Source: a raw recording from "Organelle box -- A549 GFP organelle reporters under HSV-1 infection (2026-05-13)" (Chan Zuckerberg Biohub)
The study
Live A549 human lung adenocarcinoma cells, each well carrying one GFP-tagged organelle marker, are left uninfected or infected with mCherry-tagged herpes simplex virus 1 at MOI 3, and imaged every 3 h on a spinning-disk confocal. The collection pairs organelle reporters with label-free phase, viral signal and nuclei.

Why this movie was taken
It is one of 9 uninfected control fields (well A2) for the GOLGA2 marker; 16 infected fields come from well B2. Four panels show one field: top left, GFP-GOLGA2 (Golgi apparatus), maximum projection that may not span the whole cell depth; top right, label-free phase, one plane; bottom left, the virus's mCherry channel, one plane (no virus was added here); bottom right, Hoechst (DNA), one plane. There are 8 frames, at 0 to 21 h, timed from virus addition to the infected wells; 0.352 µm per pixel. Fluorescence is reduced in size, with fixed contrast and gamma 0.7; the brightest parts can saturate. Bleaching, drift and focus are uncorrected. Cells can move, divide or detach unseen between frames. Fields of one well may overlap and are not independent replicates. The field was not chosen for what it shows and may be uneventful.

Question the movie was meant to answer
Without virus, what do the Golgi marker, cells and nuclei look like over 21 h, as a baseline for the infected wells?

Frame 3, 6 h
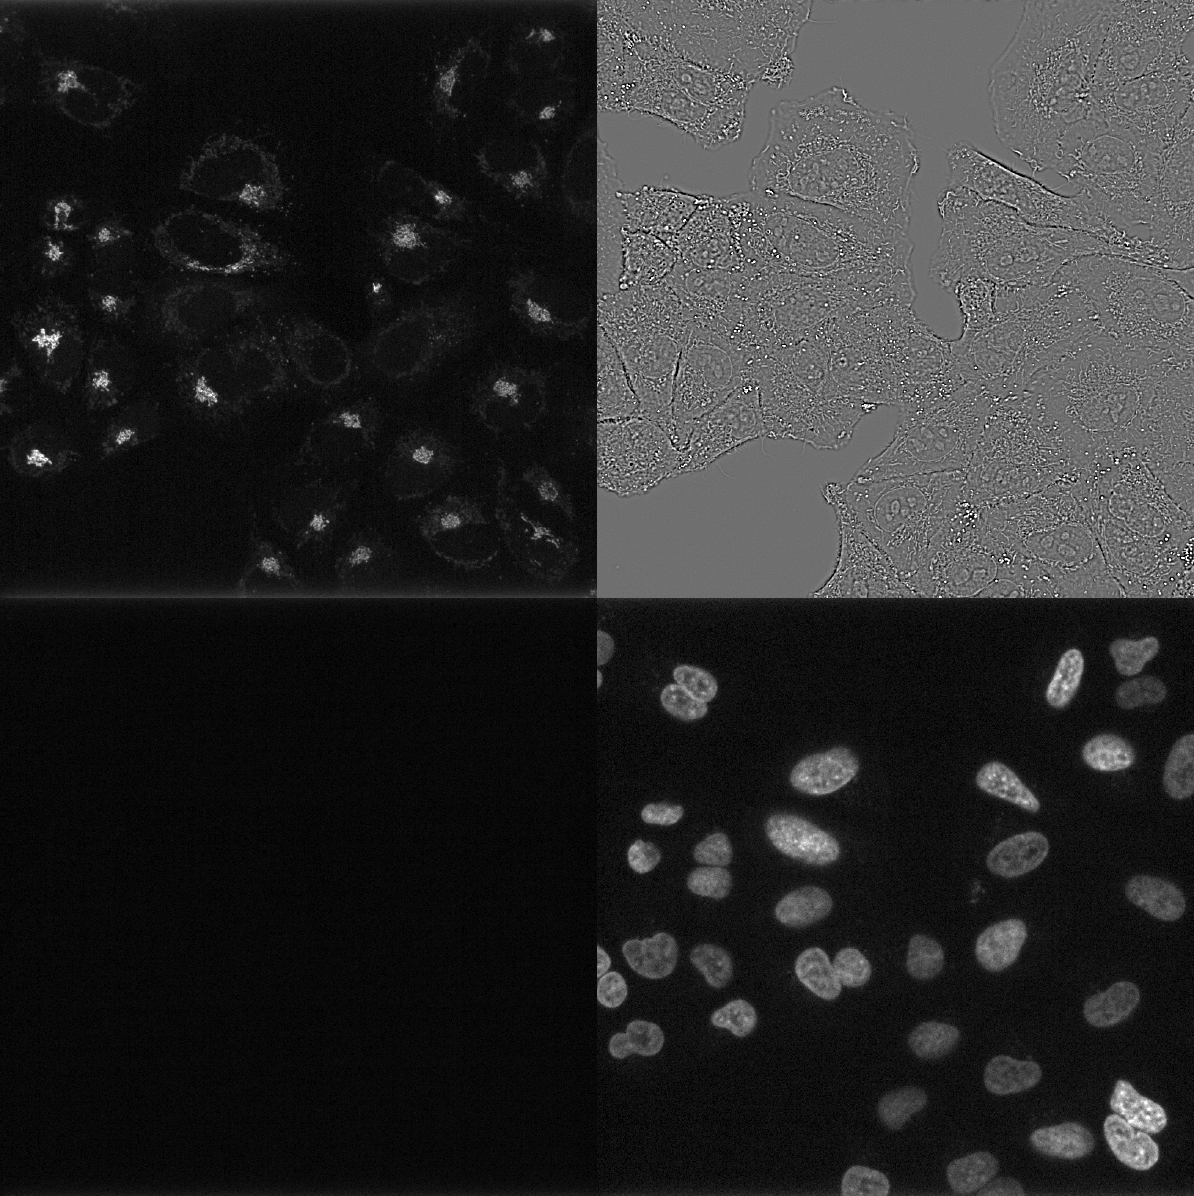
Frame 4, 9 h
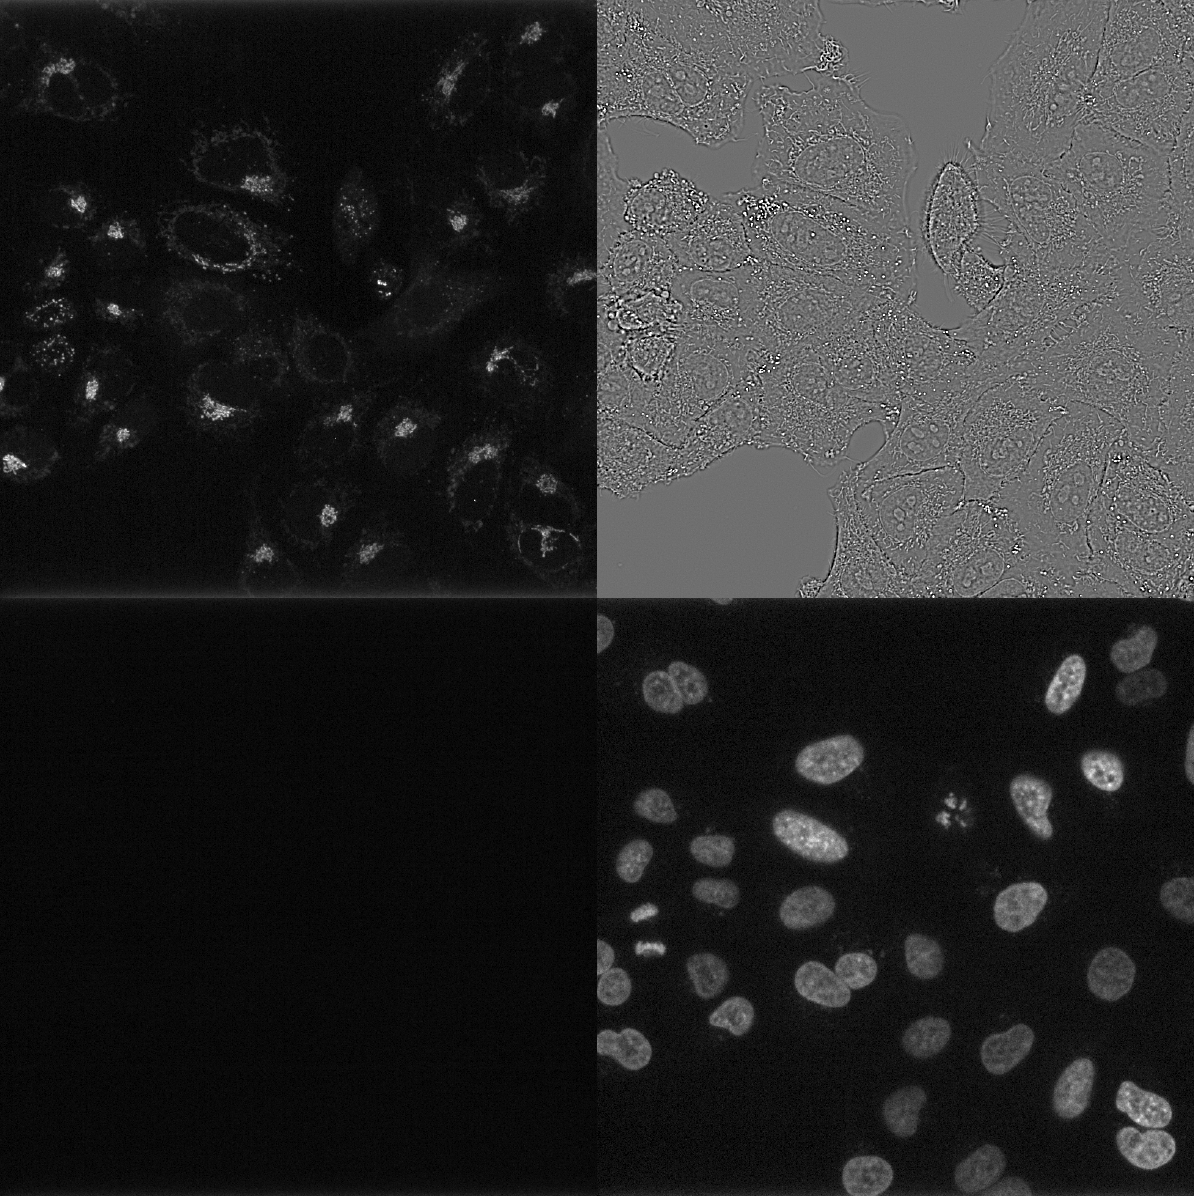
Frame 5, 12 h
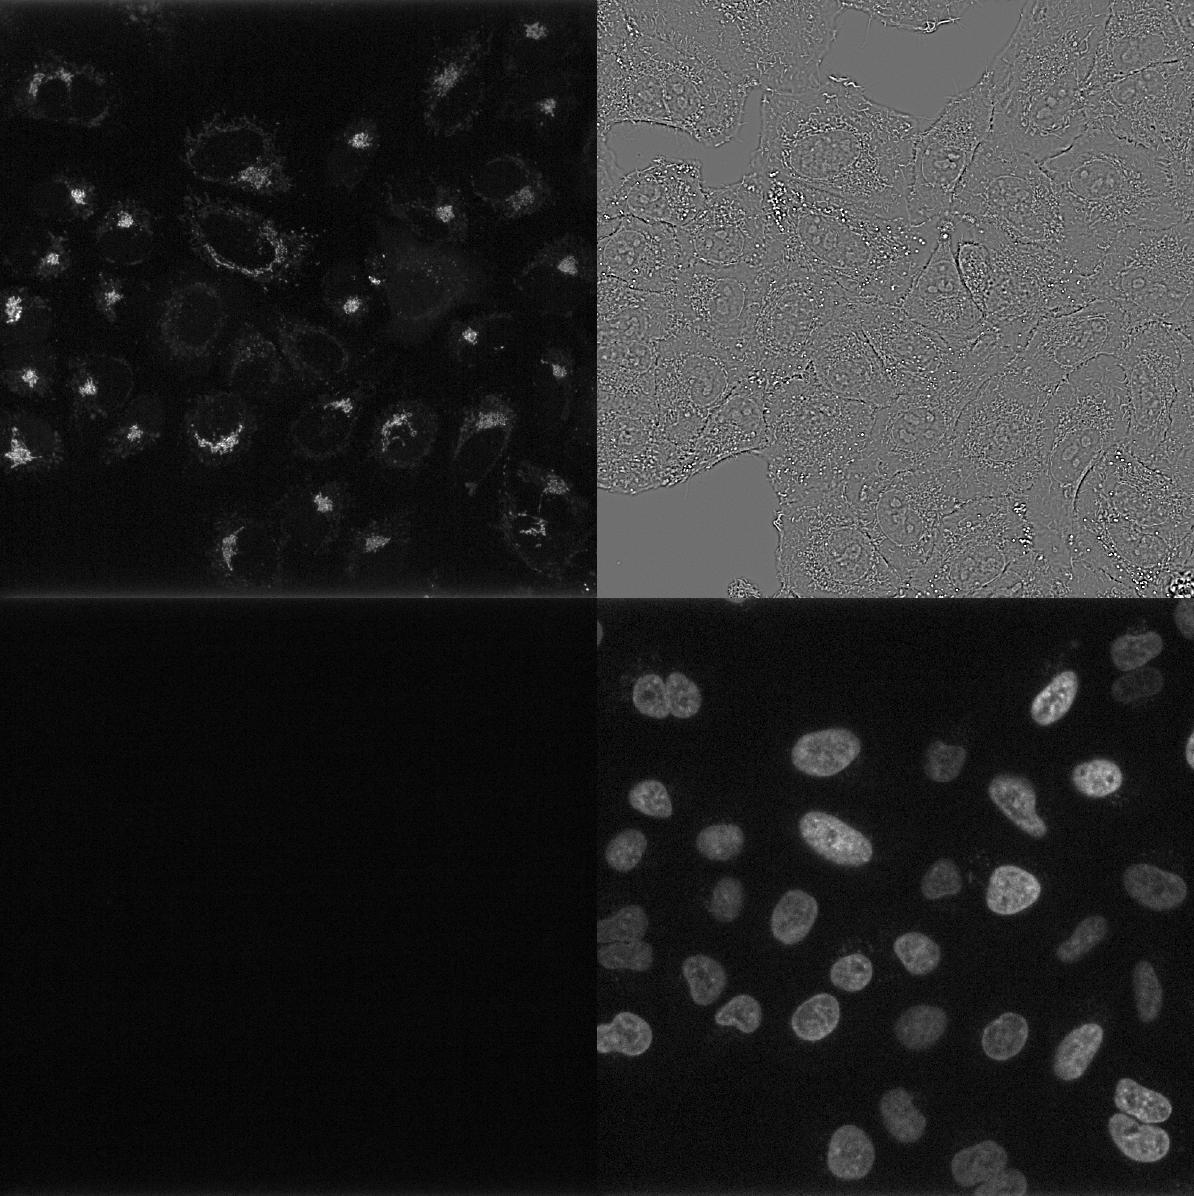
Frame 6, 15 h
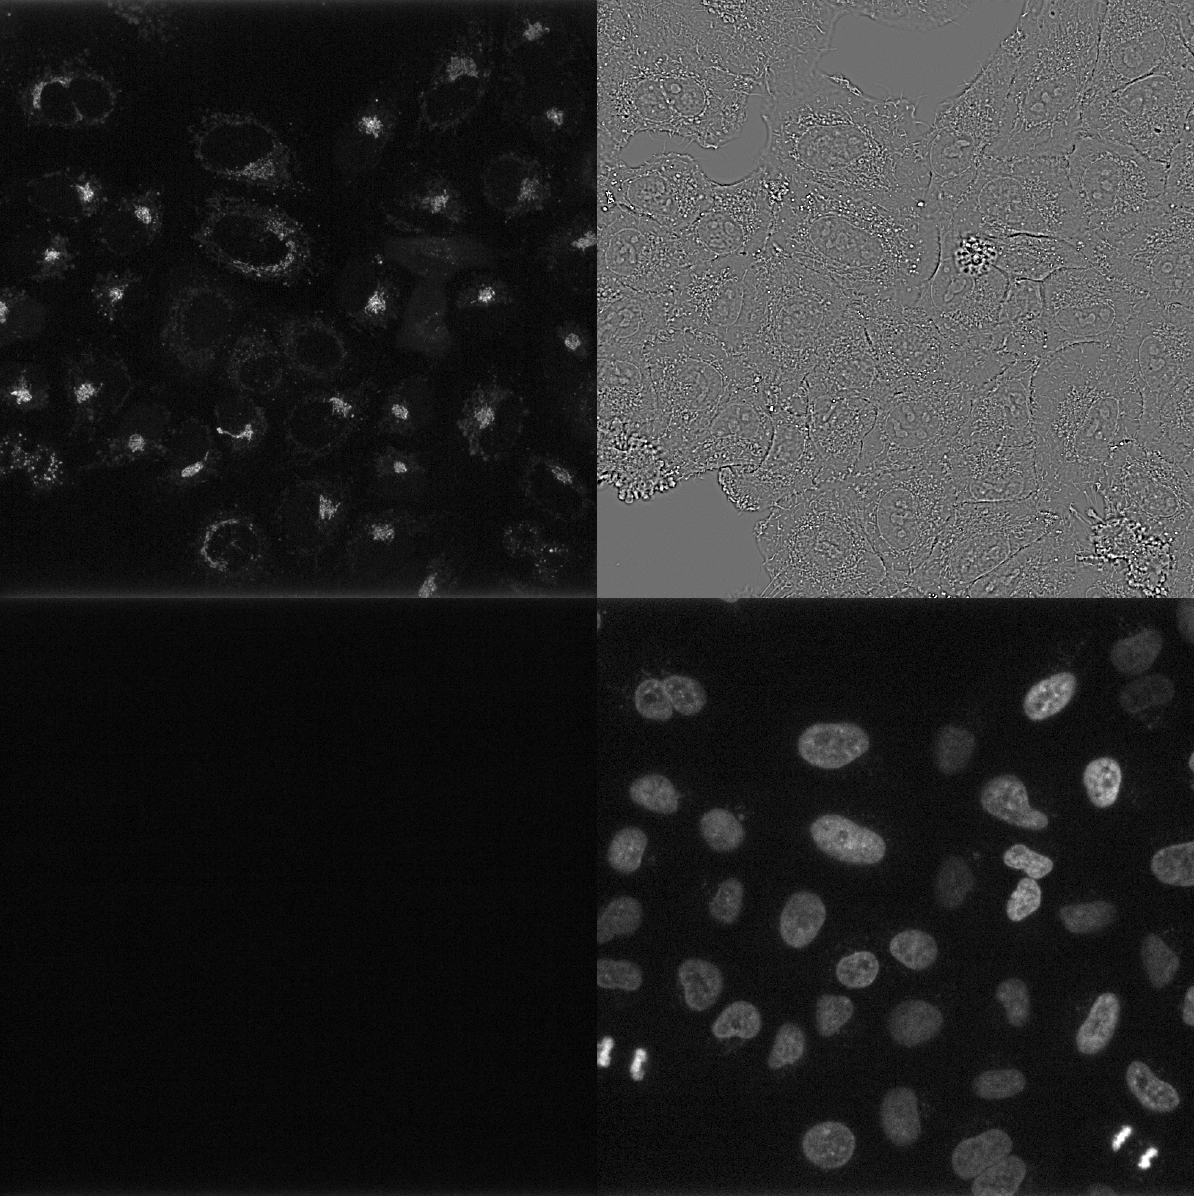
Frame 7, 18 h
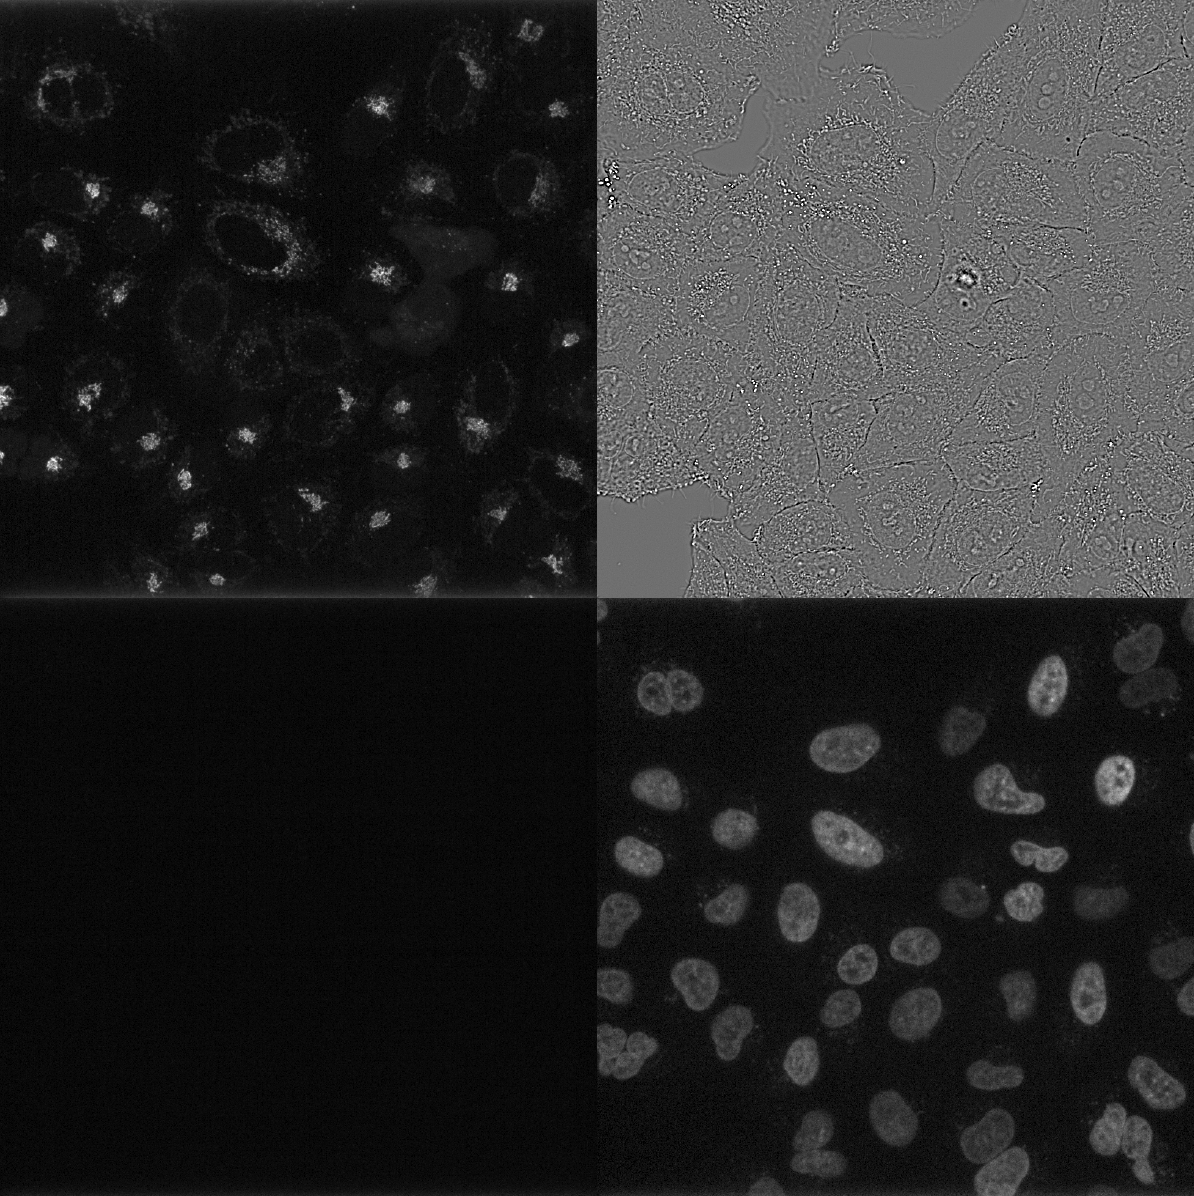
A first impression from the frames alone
Diffuse GFP without a Golgi cluster arises in one cell before mitosis and passes to both daughters. Seen: a cell with little GOLGA2 signal fills with diffuse GFP between about 6 and 12 h, before it divides. Its daughters stay diffuse to 21 h, while other daughters in the field rebuild a compact Golgi within about 3 h. Inference: because the state precedes mitosis and outlasts normal reassembly, it is not just a slow post-mitotic Golgi. Candidates are cleaved or mislocalised GFP-GOLGA2, loss of membrane recruitment, a truly altered Golgi, or higher autofluorescence. In an infected well such a cell could be misread as virus-induced Golgi loss.

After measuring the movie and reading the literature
Some uninfected reporter cells glow without marked Golgi
In uninfected lung cancer cells made to show the Golgi in green, about six cells in three fields glowed faintly all over, nucleus included, with no compact green Golgi cluster when first seen; one of them brightened during filming and both daughters kept the glow for at least 6 hours, most likely a quirk of the reporter line.

What cannot be tested here comes first: there are no parental cells, no stain for the endogenous Golgi and no record of how the tag was made. The cause of the diffuse signal is therefore open.

The observation holds for one cell and its two daughters. The cell is followed from 0 h, divides between 12 and 15 h, and the daughters are seen to 21 h. Nuclear GFP rises from 13 at 6 h to 22 at 12 h while the field median falls, and segmentation-free discs agree. Of four Golgi-low interphase nuclei trackable from 0 h, one rose and three fell. After division the upper daughter is brighter (32-37) and the lower stays flat (21-24).

Three limits apply. The cell had no Golgi cluster at 0 h, so no Golgi loss was filmed. Whether it was already diffuse is unclear, since its nuclear reading then matches other Golgi-low nuclei. And rapid Golgi rebuilding elsewhere rests on four daughters of two divisions; a candidate pair in A_2_4 shows no cluster one frame later.

Diffuse Golgi-poor cells are not confined to this lineage. About three in A_2_4 and two in A_2_6 are diffuse from 0 h, often for the whole movie. With the main cell that is about six, in three of four control fields of one well. A_2_7 gave one isolated hit, infected B_2_11 one edge candidate, and B_2_5 none. Only one of the six has a filmed onset, and none of five other movies repeats it.

I favour reporter-line heterogeneity: some cells carry green protein that is mostly not on the Golgi. Adjacent grouping suggests shared lineage, and nuclear filling suggests a small molecule; both are inferences. In one diffuse A_2_6 cell, puncta gather beside the nucleus, which favours real GFP. Its spot signal is non-monotonic, 8627 at 0 h, 3680 at 6 h, 13487 at 21 h, and two other diffuse cells lose spots. Autofluorescence remains a serious rival. Hoechst correlates with nuclear GFP in A_2_4, though not in the main field; lit cytoplasm argues against bleed-through as the cause. Maximum projection and thickening may add to the rise.

No paper accompanies the record. The nearest opened work shows overexpressed GFP-GM130 entering the nucleus as droplets. A weak, smooth, Golgi-poor subset was not found in the passages read, but uneven reporter lines are commonplace (established knowledge). The useful point is narrow: in this uninfected well, missing green Golgi clusters occur without virus, so absence of a cluster alone should not be scored as infection damage.

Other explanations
1. Raised green autofluorescence in cells lacking the tag (about 22%). For: Golgi-low cells show a dim mesh resembling mitochondria; diffuse cells have no compact cluster. Against: nuclear filling, no red rise, Golgi-like puncta in 1 A_2_6 cell. Not excluded for the main cell.
2. Soluble release, cleavage or stress degradation of GFP-GOLGA2 in a normal cell (about 6%). Against: no cluster to lose at 0 h. Endogenous Golgi untested.
3. Thickening or focus: pre-mitotic rounding or crowding changing the maximum projection (about 7% as whole cause; may contribute to the 6-12 h rise). Against: daughters stay bright 6 h later. Not tested against other pre-mitotic cells.
4. Hoechst bleed-through: unlikely, since cytoplasm is lit. Main field nuclear GFP vs Hoechst rho -0.24 to 0.00. Measurements the other way: rho 0.57 and 0.61 in A_2_4 at 0 and 6 h, 0.77 (p 0.07) among 6 Golgi-low main nuclei at 6 h, and Golgi-low nuclei have higher median Hoechst in most fields. Some contribution to nuclear readings is not excluded.
5. Neighbour moving in: unlikely, not excluded at 3 h spacing.
6. Uptake from the fragmenting neighbour: its GFP is punctate and separate; unlikely.

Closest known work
Nearest opened: PMC7160038 (passages): overexpressed GFP-GM130 enters the nucleus of HeLa cells through its localisation signal once its partner p115 is exceeded. Same: tagged GM130 off the Golgi, in the nucleus. Differs: forms droplets at high level; here smooth and weak. Left as new: only a small, Golgi-poor diffuse subset in one uninfected A549 reporter well, with one onset passing through division.
PMC6754406 (opened, passages): importin-alpha competes with p115 for GM130 in mitosis; calls GM130 a non-nuclear protein. No lasting diffuse interphase state in passages read.
PMC6972958 (opened, passages): Golgi stress degrades GM130 through p97 and proteasome, A549 included; drug or knockdown stress, not a lasting diffuse tag.
PMC6092379 (not opened, abstract): green autofluorescence rises in stressed bacteria; bears on rival 1 only.
PMC4417590 (not opened, abstract): lentiviral GFP silencing in blood progenitors; a lead on variable reporter expression.

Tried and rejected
Drift, saturation, black level and exposure: backgrounds 7-11, other nuclei decline while this cell rises. Maximum projection can inflate nuclear signal and hides depth; it could produce part of the rise, but would have to act on 1 of 4 comparable cells. Frame sampling at 3 h could hide a swap or the exact onset. Display processing: gamma inverted, but clipping at the black point biases low values. Whole-cell totals not used, masks wrong; nucleus/cytoplasm ratios from those masks (0.75-1.1 vs 0.29-0.62) are approximate and dropped as evidence for a 0 h state. Cytoplasm discs at 9-21 h partly outside the cell. Spot controls at (440,560) and (528,540) missed the Golgi or were partial; valid ones are 38586 at 6 h and 37308 at 21 h. One sibling disc at 6 h (17.4) hit cytoplasm. Diffuse counts are of nuclei: two A_2_4 nuclei may share one cell, and a split nucleus at 21 h gives 3 hits for 2 daughters.

